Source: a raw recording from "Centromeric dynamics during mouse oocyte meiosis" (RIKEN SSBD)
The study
Confocal time-lapses of mouse oocytes in meiosis, on SUMO, PIAS ligases, Sgo2 and PP2A at centromeres, and on centromeric cohesion.

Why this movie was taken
It is one of a collection in which oocytes express CENP-C alone or fused to PIAS1 or a dominant-negative PIAS1, in Sgo2+/+ or Sgo2-/- oocytes. This one is Sgo2+/+ with mNeonGreen-CENP-C, with no PIAS1 attached, so it is probably a comparison case. It is one of two recordings in its session, probably consecutive parts; which part is not stated. Left panel: fluorescence, a maximum projection of 21 planes 1.2 µm apart, so depth is lost and objects at different heights can overlap. Green is the CENP-C fusion, which targets kinetochores; magenta is H2B-mCherry (chromosomes). Right panel: transmitted light, middle plane only. Field 30 µm, 0.068 µm per pixel. Only 3 frames, about 1.79 min apart, from 0 to 3.59 min; the meiotic stage at the first frame is not recorded. Jumps of the whole field are probably the microscope re-centring. Images are smoothed, gamma 0.8, with fixed contrast per channel; bleaching is uncorrected. The recording was not chosen for what it shows and may be uneventful.

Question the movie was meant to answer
How are the chromosomes and the CENP-C signal arranged in this oocyte, and does their arrangement change over these few minutes?

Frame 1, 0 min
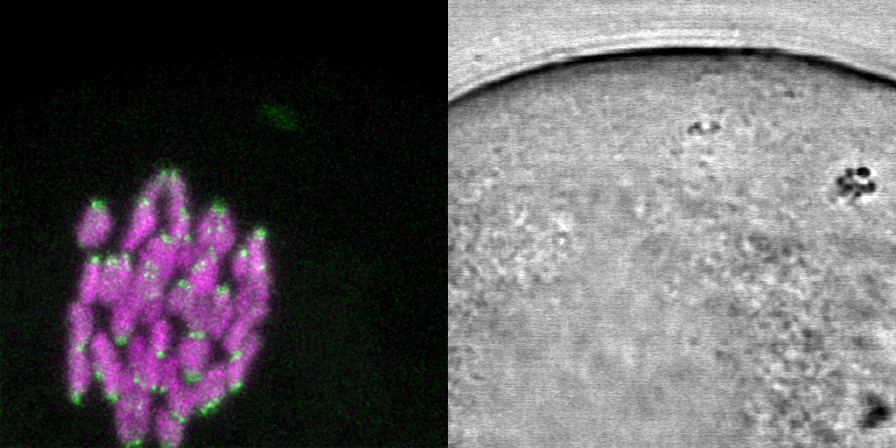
This is a mouse oocyte in meiosis. Each bivalent joins two homologous chromosomes through chiasmata and arm cohesion. Mouse centromeres lie at chromosome ends, so paired sister kinetochores cap the two ends of a bivalent that is under spindle tension. At anaphase I, separase cleaves arm cohesin, while in other work Sgo2 recruits PP2A to protect centromeric cohesin and keep sister chromatids together until meiosis II (PMC5612927). The wider study tests how tethering PIAS1, a SUMO ligase, to centromeres affects this. Here Sgo2 is present and CENP-C carries no PIAS1, so this cell probably shows the comparison behaviour.

The chromosomes are fully condensed and lie mostly along one axis, pointing toward the nearby cortex. Many CENP-C spots sit at chromosome ends as close pairs, probably sister kinetochores; they cap the cortical ends of the nearest chromosomes and the opposite ends of many deeper ones. The array is about 13 µm wide and at least 18 µm long, with its deep end cut off by the field. In another oocyte of this session, metaphase I bivalents span only about 8–10 µm along the spindle, so this array is too long for an ordinary metaphase plate. At the cortical side, a V of chromatin carries two close CENP-C spots at its apex. Because mouse centromeres are terminal, this is most simply one homolog whose sister chromatids are held together at the centromere while their arms have come apart, as happens once arm cohesin is lost. Anaphase I is therefore probably already under way, although the two homolog groups still overlap and projection could lay two neighbouring chromosomes together as a V.

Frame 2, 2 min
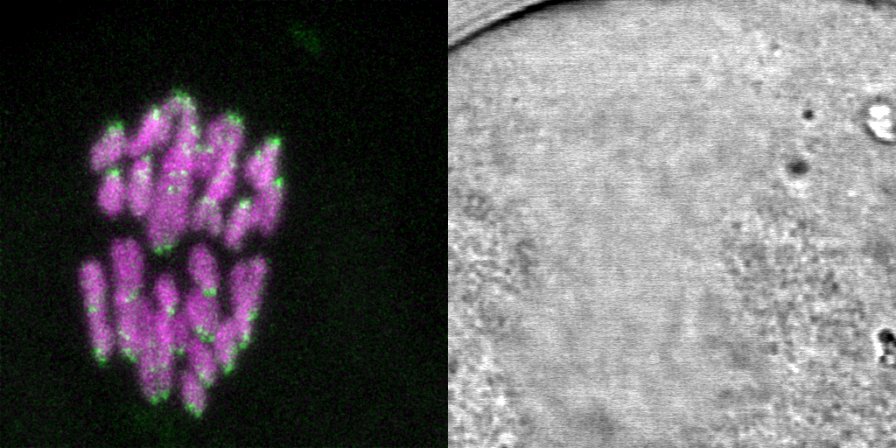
The homologs are now clearly separating, which makes anaphase I the firm reading and stretched metaphase bivalents unlikely. The single array has split into a cortical and a deep set, with an almost chromosome-free gap of roughly 2 µm between them. Discounting the whole-field shift, CENP-C caps tracked at the two outer faces moved about 2.5–3 µm farther apart, around 1.5 µm/min. Most chromosomes lead with CENP-C and trail their arms into the gap, as expected when kinetochores are pulled poleward after arm cohesin is cleaved. Spindle elongation probably contributes too, but microtubules are unlabelled.

CENP-C often remains as close pairs, consistent with sister centromeres staying joined under Sgo2–PP2A protection, though cohesin is not seen.

One exception lies at the gap: a central body in the cortical set carries CENP-C on its inward end. It may be a homolog late to leave for the deep pole, an unresolved bivalent, or overlapping chromosomes; projection cannot tell.

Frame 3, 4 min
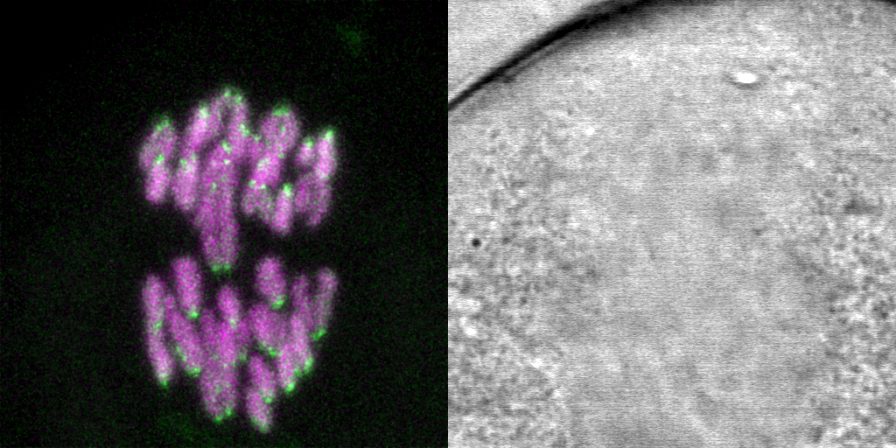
Anaphase I continues, more slowly: CENP-C caps at the two outer faces moved about 1.3–1.8 µm farther apart, or 0.7–1 µm/min, against about 1.5 µm/min before. The chromosome-free gap has widened by a similar amount. Kinetochores still lead and arms still trail in most chromosomes. In the cortical set, at least one pair of arms diverges from close CENP-C spots, as expected if sisters have lost arm cohesin but stay joined at the centromere.

The central exception has changed most. Its inward CENP-C end moved about 2 µm away from cortical neighbours and kept pace with the deep set, so its kinetochores are probably being pulled toward the deep pole. The body now reaches well into the gap, with other CENP-C spots nearer the cortex. This favours a late-separating bivalent, either still joined and stretching or two homologs sliding apart while overlapping in projection. The recording ends before it resolves, so a segregation error cannot be claimed.

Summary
In anaphase I, an oocyte cleaves arm cohesin so that homologs part. From other work, Sgo2–PP2A protects centromeric cohesin so that sister chromatids travel together (PMC5612927). At 0 min the condensed chromosomes form one array along the spindle axis, with CENP-C at chromosome ends on both outer faces. The array is at least 18 µm long, about twice the metaphase I extent in another oocyte of the session, and already holds a V of chromatin with paired CENP-C at its apex, so anaphase I has probably begun. By 1.8 min the array has split into a cortical and a deep set, establishing anaphase I. Kinetochores lead and arms trail. The outer CENP-C caps separate by 2.5–3 µm in the first interval and 1.3–1.8 µm in the second, so separation slows, though only two intervals were sampled. By 3.6 min the gap is wider, and many CENP-C spots remain close pairs, consistent with sisters still joined. A central body, probably a late-separating bivalent, reaches into the gap. Its inward CENP-C end left its cortical neighbours and kept pace with the deep set.

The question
The arrangement changes clearly: one array with CENP-C capping both outer faces (0 min) becomes two sets, each led by CENP-C on its poleward side (1.8 and 3.6 min). The movie therefore answers the question clearly for overall arrangement and direction of movement. It answers only partly for individual chromosomes, because projection overlaps them, the deep end is cut off at 0 min, and spots cannot be counted reliably. Paired CENP-C fits sister cohesion, but cohesin, Sgo2 and microtubules are not seen. One cell without a PIAS1 fusion cannot show what PIAS1 does, nor whether the central body ends correctly.

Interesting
1. The central body lengthens across the gap, with CENP-C facing the deep pole. Persistent arm cohesion, entanglement or simple overlap could explain it. I am moderately sure it separates late. Tests: longer, faster 3D imaging, with Rec8 labelling or TEV-cleavable Rec8 and topoisomerase II perturbation.

2. The sets stay broad as they part: the deep set narrows by only about 1 µm in the first interval, and neither set narrows in the second. In the second interval the inner CENP-C caps of each set nevertheless gain about 0.5 µm on the outer ones along the axis. Spindle elongation may carry whole sets apart (mouse oocyte spindles lengthen by about 7 µm in anaphase I, PMC7341875), with some poleward movement within each set; broad spindle poles would also limit sideways convergence. Moderately sure of the pattern, unsure of the cause. Test: label microtubules and poles, track kinetochore-to-pole distance, and photobleach marks on the spindle.

3. The foremost cortical CENP-C caps appear 1–2 µm nearer the cortex at the end than at 0 min, while deep caps lie about 1 µm farther from it. Movement in both directions fits homolog separation or spindle elongation better than migration of the whole spindle alone, although spindles do migrate faster after anaphase onset in other work (PMC7341875). Low confidence, because the cortex is seen in one plane, mostly out of the field later, and the field moved. Test: membrane labelling in 3D, with and without actin inhibition.

